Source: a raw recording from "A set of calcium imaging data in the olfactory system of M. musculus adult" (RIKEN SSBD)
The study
The authors use in vivo two-photon GCaMP imaging at several stages of the adult mouse olfactory system (sensory neuron cell bodies, their axon terminals in the bulb, and mitral/tufted cells) to compare activity during nasal airflow and during odors.

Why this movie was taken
It is trial 1 at airflow rate 300 (probably mL/min) in field posterior3, one of repeated trials in this field that also include rates 50 and 100. The signal is GCaMP (variant not recorded) in olfactory sensory neuron axon terminals in glomeruli. Both panels show the same 509 x 509 µm field, 1.99 µm per pixel. Left: fluorescence in gray, lightly smoothed. Right: dF/F against the mean of 0-9 s; black no change, red +12%, yellow +32%, white +60% or more, blue -10%, cyan -20%. There are 104 frames, 0.429 s apart, 0.0 to 44.2 s, as a 3-frame running mean, which blurs timing. Stimulus times are not recorded; onset near 13 s is only inferred from sampled trials of the series, and the end is unknown. Motion and bleaching are uncorrected. Single sniffs cannot be resolved, and fast flicker or banding may be aliasing.

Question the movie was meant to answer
Does nasal airflow at this rate change calcium signals in sensory neuron terminals and, if so, in which glomeruli and when?

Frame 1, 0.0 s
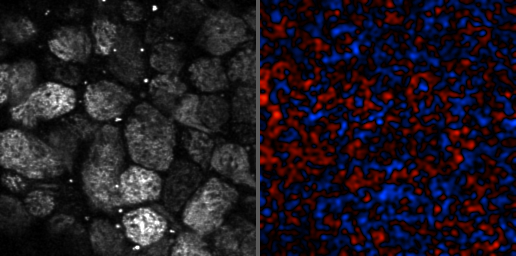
Sensory neuron axons from the nose end here in the olfactory bulb, packed into some thirty glomeruli, mostly about 60-120 µm across and separated by dark gaps where the labelled terminals are absent. In mice generally, axons of neurons expressing the same odorant receptor converge on the same few glomeruli, so each one reports roughly one receptor's input. Spikes arriving from the epithelium open calcium channels in the terminals, and the calcium both brightens GCaMP and triggers glutamate release onto mitral and tufted cells; local interneurons can restrain that entry presynaptically. Many olfactory sensory neurons are also known to respond to mechanical pressure, through the cAMP cascade that odors use, so airflow alone could drive some glomeruli. This trial tests that.

The terminals now appear to be at rest. Relative to the 0-9 s mean, calcium varies only in small, weak patches of both signs that ignore glomerular borders, which fits shot noise, with breathing-related flicker or slight motion possibly adding the faint bands. Some glomeruli are several times brighter than their neighbours, but that probably reflects GCaMP level, axon density, depth or resting calcium, and does not identify which will respond. Ongoing respiratory input cannot be excluded, because single sniffs are not resolved.

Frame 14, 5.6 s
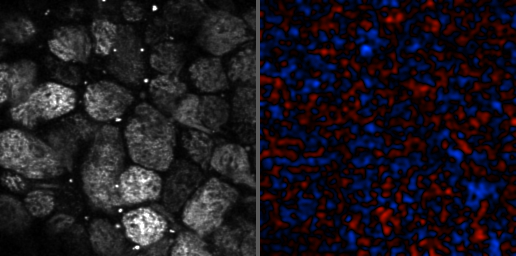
The sensory neuron terminals remain at rest: no glomerulus gains or loses calcium as a whole and keeps the change over these 5.6 s. Resting GCaMP brightness keeps the same ranking, and the weak rises and dips around the 0-9 s mean keep rearranging without following glomerular outlines. A few patches gather over parts of glomeruli, such as a small rise in one small glomerulus and near one corner of the field in the first two seconds, then a dip over part of a large glomerulus around 5 s. Each fades or is no stronger than the surrounding flicker, so spontaneous or breath-driven input is possible, but noise or slight tissue movement explains them as well.

This quiet period falls before the inferred airflow onset and lies inside the baseline window. It therefore sets the bar for a real response: a rise that fills a glomerulus, stops at its border and lasts across frames.

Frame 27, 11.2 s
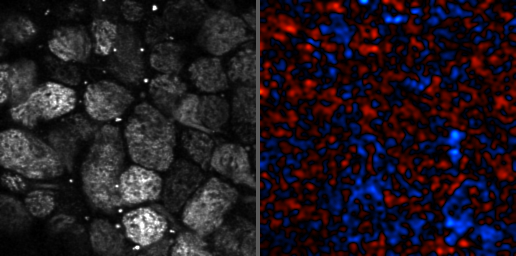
The sensory neuron terminals are still essentially at rest, and no glomerulus has shown a border-to-border calcium rise by 11.2 s. The fluctuations have become more regional. From about 9.4 s, part of the large oblong glomerulus near the lower right corner sits slightly below baseline, and the dip spills into its dim neighbour. By 11.2 s, weaker dips also cover the lower part of the large elongated glomerulus near the centre. A small narrow glomerulus near the top rises faintly from 8.6 s, then becomes patchy.

These dips outlast the earlier flicker, so slightly lower tonic or breath-driven input, or presynaptic inhibition, is possible. However, they cross glomerular borders, cover only parts of glomeruli and stay near 10%, while the upper field leans weakly positive. Slight tilt, focus drift or breathing motion is therefore the likelier cause. Nothing here yet shows an airflow response.

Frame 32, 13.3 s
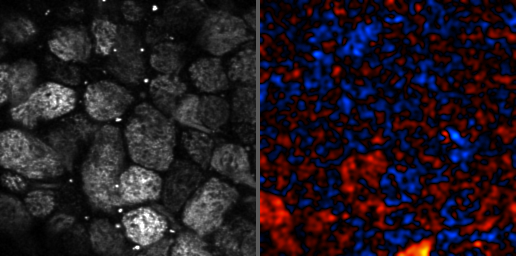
Sensory neuron terminals in a few glomeruli begin to load calcium at 13.3 s, the first change here that looks like a real response. The strongest rise is in a dim glomerulus cut by the lower edge, beside the brightest one, already near +20% on average and +30% in parts. The dim lower-left-edge glomerulus also rises, by about 8%, and the middle to lower part of the large elongated glomerulus, which had been slightly below baseline until 12.9 s, gains about 5%. Its bright neighbour turns slightly low, so that rise stops near a glomerular border, unlike the earlier dips.

Onset near the inferred 13 s suggests airflow is driving selected receptor populations, by pressure or by carried odor; this frame cannot separate them. The running mean probably understates the rise and blurs its start. The weak upper-field dips and paired opposite spots in one small glomerulus look more like tissue shift. Whether the rises last will decide.

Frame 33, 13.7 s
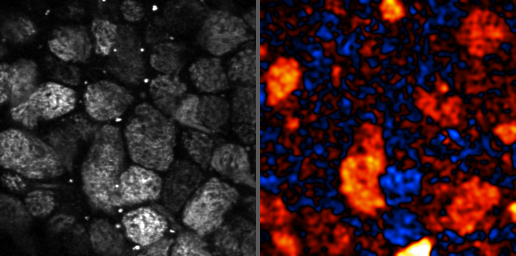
Airflow, if it began near 13 s as inferred, is now loading calcium into the terminals of roughly ten glomeruli, and the response is clearly selective. The dim lower-edge glomerulus climbs to nearly +60%. The elongated glomerulus fills almost to its outline at about 15%, strongest in its middle and lower part, while a left-hand glomerulus and a small one at the top reach about 20%. The large oblong glomerulus, earlier below baseline, and the large upper-right one rise by about 10%. The dim lower-left-edge glomerulus, among the first to rise, gains nothing more. The large central glomerulus stays near baseline beside its active neighbour, so whole-field drift cannot explain this. Near-synchronous recruitment probably means many receptor populations are driven together, by pressure or carried odor; differing amplitudes suggest differing sensitivity.

The bright neighbour's dip now matches its outline at about -5%, and the brightest glomerulus dips nearly as much. Both begin with the rises rather than before them, so they probably belong to the same event. Presynaptic inhibition by local interneurons or lost breath-driven input could do this; a local focus change is not excluded.

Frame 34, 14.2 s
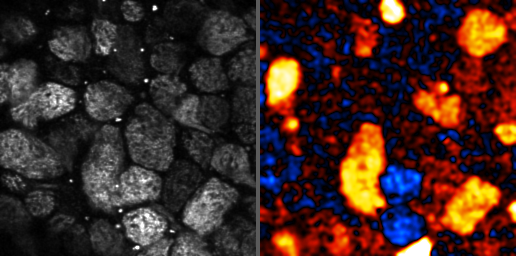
Most driven sensory neuron terminals keep taking in calcium faster than they clear it, so the response deepens mostly within the glomeruli already recruited. The left-hand and small top glomeruli climb to about 45-55%, while the elongated, large oblong and upper-right ones reach roughly 25-30%. Each now fills nearly to its border, as expected if most axons of one receptor population are driven together. A notched patch right of centre, which may span two glomeruli, also strengthens, and the narrow glomerulus near the top joins at about 11%. The dim lower-left-edge glomerulus goes the other way, slipping from about 7% to 4%. The large central glomerulus stays near baseline, so selectivity holds. GCaMP kinetics and the running mean both stretch this climb, so the small lags do not establish a firing order.

The brightest glomerulus now dips across its whole outline, like its neighbour, at about -7 to -8%. Two whole-glomerulus decreases deepening alongside the rises make focus drift less likely and favour reduced tonic input or presynaptic inhibition, though neither is tested here.

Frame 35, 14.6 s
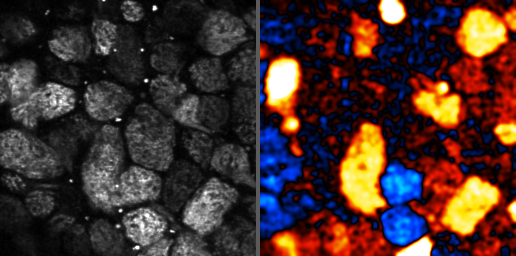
Sensory input still outpaces calcium clearance in most recruited terminals, but one population reverses from gain to loss. The dim lower-left-edge glomerulus, among the first to rise, swings in less than half a second from about +4% to -8%, so its drive was brief or was overtaken by suppression. The left-hand glomerulus now reaches at least +60% through most of its area, with the tiny glomerulus-like spot below it at over 40%. The elongated, oblong, upper-right and notched ones reach about 35-40%. The upper end of the elongated glomerulus is catching up with its middle, as expected if its axons share one receptor population and input. The large central glomerulus still barely changes.

The adjoining bright pair falls further, to about -10 to -12%. Part of the large glomerulus at the left edge begins to dip, by about 5% on average and patchily. In other work, GABA-B inhibition of these terminals is largely confined within a glomerulus (PMC7335155), so for glomeruli that only lose calcium, airflow may instead reduce their receptors' tonic input, for example by clearing ambient odor. For the one that reverses, inhibition following its own excitation is also possible.

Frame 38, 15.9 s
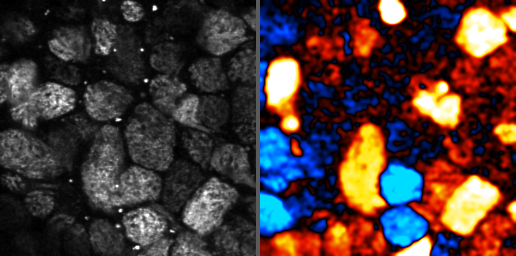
Receptor populations now diverge in time course. Terminals of the lower-edge glomerulus are already losing calcium: its fluorescence, which the saturated map hides, is down by about a fifth of its peak response at 14.6 s. The elongated glomerulus stops gaining and holds near 35%, perhaps slipping slightly, so entry and clearance there are about balanced. The oblong, upper-right and notched glomeruli still climb, to about 50-55%. One steady airflow could produce this if sensory neurons differ in sensitivity or adaptation, though GCaMP kinetics may contribute.

The decreases deepen too, at different rates. The elongated glomerulus's bright neighbour falls to -20% or lower, while the brightest glomerulus sinks more slowly, to about -16%. The dim lower-left-edge glomerulus, which had first risen, drops to about -20% within a sharp, rounded border, which argues against tissue shift. The large one above it fills in but stays uneven. Losses this large imply that these terminals held appreciable calcium at baseline, probably from ongoing input that airflow now reduces; endogenous and airflow-driven firing of these neurons at rest is reported in awake mice (PMC13116878). Presynaptic inhibition remains possible.

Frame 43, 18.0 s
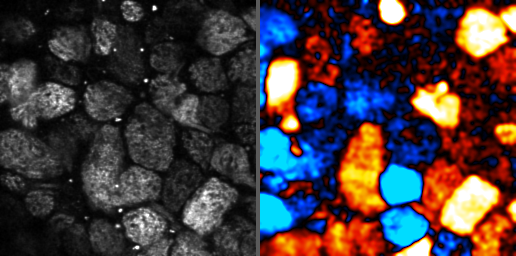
Airflow-driven input is now losing ground in several receptor populations while it holds or grows in others. The elongated glomerulus slides steadily from about 35% to 26% across its whole area, so clearance now exceeds calcium entry there. The left-hand glomerulus loses about a fifth of its peak response and the lower-edge one keeps easing, both hidden by the map's +60% ceiling but visible in fluorescence. Their sensory neurons are probably adapting, though growing presynaptic inhibition would look the same. Meanwhile the oblong glomerulus climbs to nearly 55%, and the upper-right and notched ones hold, so neither bleaching nor an early end to airflow explains the declines.

The decreases deepen more slowly and recruit later. The brightest glomerulus keeps sinking to about -19%, and the large left-edge one also reaches -20% over much of its area. From about 16.3-16.7 s, two mid-upper glomeruli left of centre sink to about -6 to -10%. One dip spills past its border, so scattered neuropil signal or slight drift may contribute. This gradual fall fits calcium and GCaMP relaxing after ongoing input drops.

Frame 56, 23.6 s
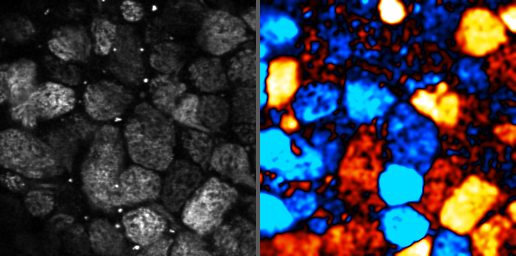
Input to the driven terminals first weakens at receptor-specific rates, then begins to drop in many at once. Until 23.2 s the elongated glomerulus fades from about 26% to 15%, the upper-right one from its peak near 55% to about 41%, and the left-hand one to about 50%, while the oblong one peaks near 19 s and still holds about 45%. Sensory adaptation at different rates fits this best, with presynaptic inhibition possible. Between 23.2 and 23.6 s the elongated, oblong and upper-right glomeruli each lose another 5-8 points together, which suggests that a shared drive, probably the airflow, is being withdrawn. The small top one stays at 60% or more.

The decreases meanwhile keep deepening and recruiting. One mid-upper glomerulus reaches almost -20%, the left-edge one is at -20% nearly throughout, and the large central glomerulus, earlier my near-baseline control, now dips across its outline to about -8%. The narrow upper glomerulus gives up its gain, and one below the upper-right glomerulus goes from a small gain to a dip, so some populations receive a mixture of drive and suppression. Slow focus drift may add a few percent, but cannot explain such unequal changes.

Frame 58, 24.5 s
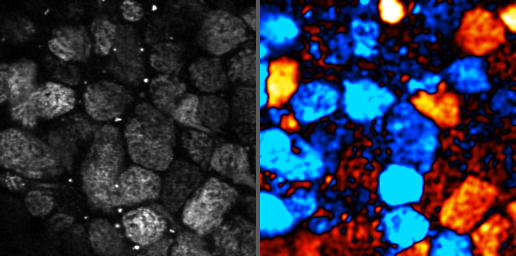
Airflow drive to the sensory neuron terminals has probably just stopped, because calcium now falls fast and together across the recruited glomeruli. In under a second the upper-right, oblong and notched glomeruli drop from about 36-43% to 17-24%, the dim lower-edge one from near 55% to about 20%, and the elongated one to baseline. The earlier sag took several seconds and differed between receptor populations; this shared, steeper fall suggests a common input was withdrawn, leaving calcium to be cleared. The onset and this fall are about ten seconds apart.

Some populations fall through baseline. The narrow upper glomerulus goes from about zero to -13%, the one below the upper-right glomerulus doubles its dip to about -12%, and one mid-upper glomerulus also deepens. Losing the drive may unmask suppression that was present beneath it and lifts more slowly. The brightest glomerulus, by contrast, begins to ease. If airflow had suppressed tonic input, that input must return with a lag; lasting inhibition or some focus drift remains possible.

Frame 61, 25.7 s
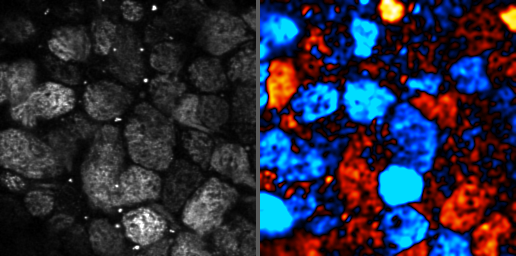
Sensory neuron terminals keep clearing calcium after the probable end of airflow, and most receptor populations whose calcium had fallen are starting to recover. The upper-right glomerulus decays from about 17% to 4%, and the oblong and notched ones to about 10%. The left-hand and small top glomeruli fall too but keep more of their larger responses, near 19% and 43%. The parallel decay supports withdrawal of a shared drive, with GCaMP kinetics setting part of its pace.

The brightest and large left-edge glomeruli ease from about -19% to -13%. The elongated glomerulus's bright neighbour still reads -20% because the map saturates there, but its fluorescence has regained about a fifth of what it lost. Tonic or breath-driven input is probably returning in these, or inhibition lifting. The dim lower-left-edge glomerulus shows no return even in fluorescence, so recovery is receptor-specific.

The elongated glomerulus, which had just reached baseline, climbs again to about 6%, a little more through its middle, perhaps as breath-driven input resumes. The narrow upper one, activated early, instead sinks to nearly -20%, so one population can go from gain to loss.

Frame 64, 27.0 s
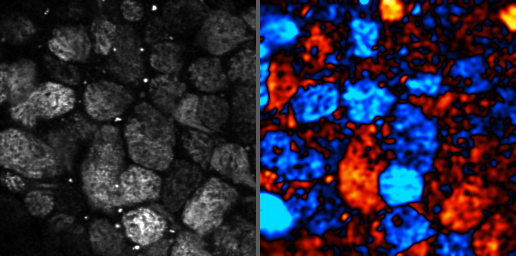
Sensory input returns to the elongated glomerulus as a true second rise, while terminals in the other driven glomeruli clear calcium or hold. The elongated one climbs steadily from about 6% to 12% across most of its area, strongest in its middle and lower part as at onset. The left-hand glomerulus decays to about 9%, the small top one to just under 30%, the upper-right one almost to baseline, and the oblong one holds near 10%. Slow clearance cannot produce a new rise, and the border with its depressed neighbour argues against drift. Because it overshoots baseline, restored resting input alone is not enough. An offset or rebound response of these rapidly adapting neurons, or release from presynaptic inhibition, is possible.

Recovery from the decreases also widens: one mid-upper glomerulus and the narrow upper one ease to about -15%, the other mid-upper one more slightly to about -10%, and the brightest to about -9%, while the elongated glomerulus's neighbour continues the return it had begun. The dim lower-left-edge glomerulus stays at -20% or lower, with only a trace of return in its fluorescence, so tonic input probably returns at receptor-specific rates.

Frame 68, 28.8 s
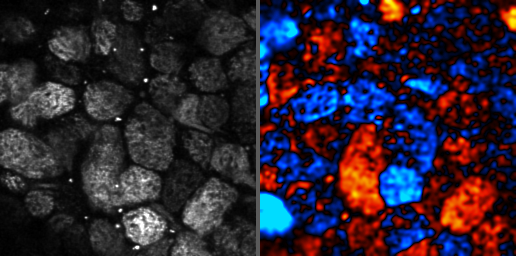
Terminals whose calcium had fallen recover broadly, while the elongated glomerulus's second rise slows and nearly levels off at about 14%. The oblong glomerulus gains only about three points, from 10% to 13%, barely beyond its flicker, so a second rise there is not established and the rebound still looks strongest in one receptor population. A few spots brighten in the small glomerulus between the notched patch and the oblong one, but these do not fill it and it showed opposite spots near airflow onset, so slight tissue shift explains them as well. Resumed breath-driven or ambient-odor input, briefly stronger than before, remains possible for the elongated population.

The decreases shrink alongside this. The elongated glomerulus's neighbour eases to about -15%, the mid-upper pair to about -8%, and the brightest and large left-edge ones to within about 5% of baseline. The dim lower-left-edge glomerulus still reads -20% or lower, but its fluorescence has begun to climb slowly from its floor. So broad an upward shift could include slight focus change, but the small top glomerulus keeps falling and the rates differ between glomeruli, so recovery remains glomerulus-specific.

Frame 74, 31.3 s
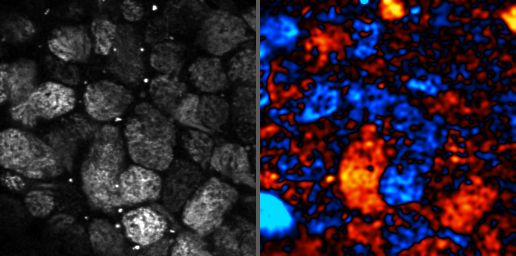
The elongated glomerulus now holds its second rise while the depressed terminals keep recovering. Its calcium stays near 15-16%, strongest in the middle, and the oblong one returns from about 13% to 11%, a change no larger than its flicker. During airflow the elongated population faded much more than the oblong one, yet it now carries the larger late signal. The second rise is therefore probably not a weaker repeat of the airflow drive. Resumed breath-driven or ambient-odor input could favour different receptors, or local inhibition could lift for longer in the elongated glomerulus.

Recovery from the decreases continues slowly. The elongated glomerulus's bright neighbour eases from about -15% to -9%, and the brighter mid-upper and narrow upper glomeruli also weaken to about -5%. Rates this unequal make a uniform focus shift, which I allowed at 28.8 s, less likely. The large central glomerulus stays patchily low at about -3%. The dim lower-left-edge one remains at the map's -20% limit, but its fluorescence continues to rise, so its tonic input is probably returning too, only more slowly.

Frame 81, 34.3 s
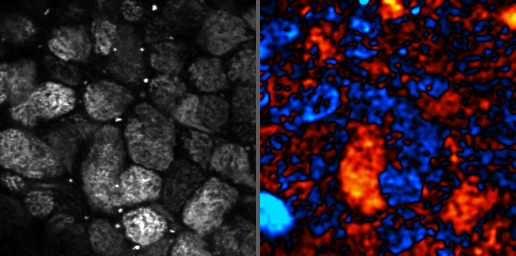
Input to the sensory neuron terminals changes little over these three seconds, apart from a slow return toward baseline in the glomeruli that had lost calcium. The elongated glomerulus holds near 15% and the oblong one near 10%. Calcium held this long after airflow probably ended suggests ongoing entry, probably breath-driven or ambient-odor input, rather than slow clearance alone. The small top glomerulus, by contrast, falls from about 25% to 16%.

The elongated glomerulus's bright neighbour eases from about -9% to -6%, still sharply bounded, and the upper-left glomerulus also weakens to about -5%. The dim lower-left-edge glomerulus first shows patches above the map's -20% limit. Its fluorescence shows that this is a continuation rather than a start: it has been climbing for about six seconds and has now regained nearly a quarter of what it lost, so its input is probably returning, far more slowly than elsewhere. The large central glomerulus remains about 3% low, where focus drift could contribute.

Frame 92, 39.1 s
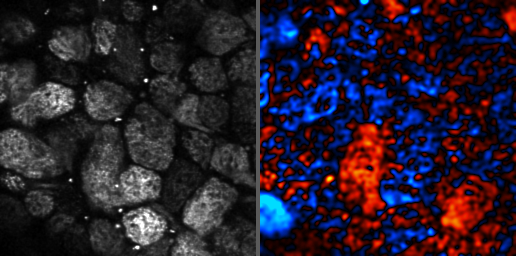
The sensory neuron terminals drift slowly back toward their resting calcium, with no new glomerulus recruited. The elongated glomerulus slips from about 15% to 11% over these five seconds, along its whole length. This is far slower than the fall after airflow probably stopped, so the input behind its second rise is probably waning rather than being cut off. The small top glomerulus, slow to clear since airflow, also falls, to about 8%. The oblong one stays near 10-13% until 38.2 s, then becomes uneven and stronger toward one end, so no clear second rebound is established.

The dim lower-left-edge glomerulus now rises above the map's -20% limit over much of its area, and its fluorescence has regained about 40% of its loss, supporting a slow return of its tonic input. The elongated glomerulus's bright neighbour stops recovering evenly: part nears baseline while its lower edge dips again to about -8%. One receptor population should change more uniformly, so slight tissue shift probably contributes there and in the oblong one.

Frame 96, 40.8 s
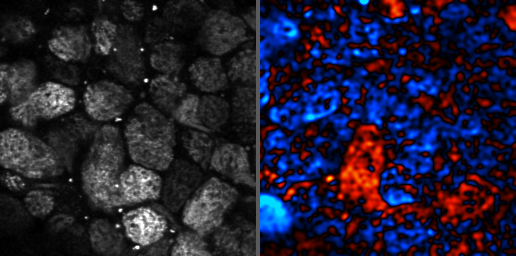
The oblong glomerulus loses about half of its small late calcium gain while the elongated one holds. Terminals in the oblong glomerulus go from about 9% to 4% by 39.9 s, then stay there. The loss reaches the end that was still strong at 39.1 s after the other end had already faded, so weaker input and slight tissue shift are both possible. The elongated glomerulus stays near 10% along its length, which points to continuing entry, probably breath-driven or ambient-odor input, and means the waning I described has at least paused.

Recovery from the decreases also stalls. The elongated glomerulus's bright neighbour keeps its dip along the lower edge, and the brighter mid-upper glomerulus is low mainly along its rim. Such edge-bound losses suggest displacement more than a receptor-wide change in input. The whole field, especially its upper part, leans about 1% more negative, too little to explain the oblong's fall; slight drift could contribute. The dim lower-left-edge glomerulus holds near -16%, with no clear further return.

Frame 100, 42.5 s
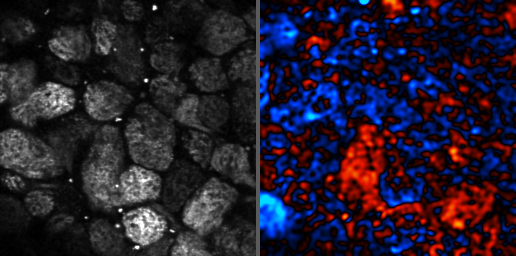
Calcium rises slightly again in the terminals of the oblong glomerulus, so part of the loss I described at 40.8 s was a temporary dip. It climbs gradually from about 4% to 7%, mostly toward its lower end, a change close to its flicker, so fluctuating breath-driven or ambient-odor input is possible but not established. A bright focus appears in the small glomerulus between the notched patch and the oblong one, while the rest of that glomerulus barely changes. It is the same glomerulus that showed opposite paired spots near airflow onset, so slight tissue shift explains the focus better than new input. The notched patch itself stays near baseline.

The elongated glomerulus holds near 9%. Its bright neighbour's lower-edge dip eases but now traces a thin rim, which fits displacement better than a receptor-wide change. The dim lower-left-edge glomerulus eases further, to about -14%, with roughly half of its lost fluorescence regained, so its tonic input appears to be returning but is still well short of baseline.

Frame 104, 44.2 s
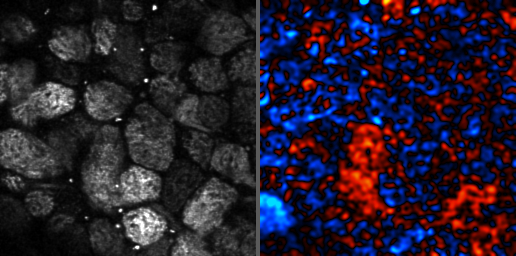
The sensory neuron terminals end the trial nearer rest but not fully reset. The mid-upper pair, which lost calcium late in the airflow, eases further to about -2%: one is now close to baseline, and the brighter one keeps mainly a thin low rim, so slight displacement probably explains much of what remains there. The elongated glomerulus's bright neighbour also approaches baseline, apart from a small low patch.

The elongated glomerulus still holds near 9%, consistent with ongoing breath-driven or ambient-odor input. The oblong one stays patchy near 7%. The focus in the small glomerulus beside the notched patch fades within about a second without spreading, as expected of slight tissue shift rather than receptor-wide input. The dim lower-left-edge glomerulus is still about -13% and has regained roughly half of its lost fluorescence, so its return is slow but under way. General bleaching is an unlikely cause, because the field as a whole is back at its starting brightness.

Overall, the trial supports selective, receptor-specific gains and losses of calcium during the inferred airflow, but cannot separate pressure from carried odor.

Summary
Olfactory sensory neuron axons, sorted by receptor in mice generally, deliver nasal input to bulb glomeruli, where spikes load terminals with calcium and GCaMP brightens. Until about 13 s the terminals showed only weak fluctuations that crossed glomerular borders. From 13.3 s, near the inferred airflow onset, roughly ten glomeruli gained calcium almost together, most of them reaching about 35% to over 60%. Others lost calcium, starting with the bright neighbouring pair and spreading over ten seconds to -20% or lower; the dim lower-left-edge glomerulus rose for about a second, then fell deeply. During airflow the lower-edge, elongated and left-hand glomeruli faded from 14.6-16 s while the oblong one peaked near 19 s, probably because their neurons adapt differently. Between about 23.4 and 24.5 s calcium fell quickly in the driven glomeruli, so airflow had probably stopped. Most decreases then recovered over seconds to more than 15 s, while the elongated glomerulus rose again from baseline to about 15% by 31.3 s. At 44.2 s it was near 9%, and the dim lower-left-edge glomerulus had regained about half of its loss.

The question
Largely answered for when and where. Calcium changes, near the inferred airflow onset, in a selective set of glomeruli. At 14.2 s the elongated, oblong, left-hand, small top, upper-right, notched and lower-edge glomeruli gain calcium while the adjoining bright pair loses it. By 24.5 s decreases also cover the mid-upper pair, left-edge, large central and dim lower-left-edge glomeruli. Sharp borders and opposite signs in neighbours argue against whole-field drift, and three further trials at this rate show the same main gains and losses, with onset near 13 s and the fast fall near 24 s. Attribution to airflow remains inferred, because stimulus times are unrecorded. The movie cannot separate pressure from carried odor or resolve sniffs. Bleaching is negligible over the trial; small displacement weakens the late, edge-bound changes.

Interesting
First, many decreases were large and built slowly. Airflow may reduce tonic or breath-driven input, or interneurons may inhibit the terminals. The decreases are convincing; the cause is open. In single trials at rates 50 and 100 the elongated glomerulus's bright neighbour fell almost as far, whereas the oblong glomerulus's gain was much smaller, so losses may need less flow than gains. Blocking GABA-B and D2 receptors in the bulb, and imaging the sensory neuron cell bodies, would separate these causes.

Second, the elongated glomerulus fell to baseline at 24.5 s, then gained calcium again within about a second. This could be an offset response, release from inhibition or resumed breathing input. I am fairly sure of the rise, which recurs in the three repeats, but not of its source. Varying airflow duration while recording respiration, with and without tracheotomy, would test it.

Third, some populations reverse sign. The dim lower-left-edge glomerulus rose at 13.3 s and was below baseline by 14.6 s; the narrow upper one gained calcium at 14.2 s and was near -20% by 25.7 s, mostly through a sharp drop when airflow probably ended. Both recur in the repeats, so tissue shift is unlikely. In the single trials at rates 50 and 100 the lower-left-edge gain persisted instead, so stronger flow may turn brief drive into suppression. More trials at each rate, using clean air and cAMP-pathway mutants, could show whether these responses are pressure-driven.

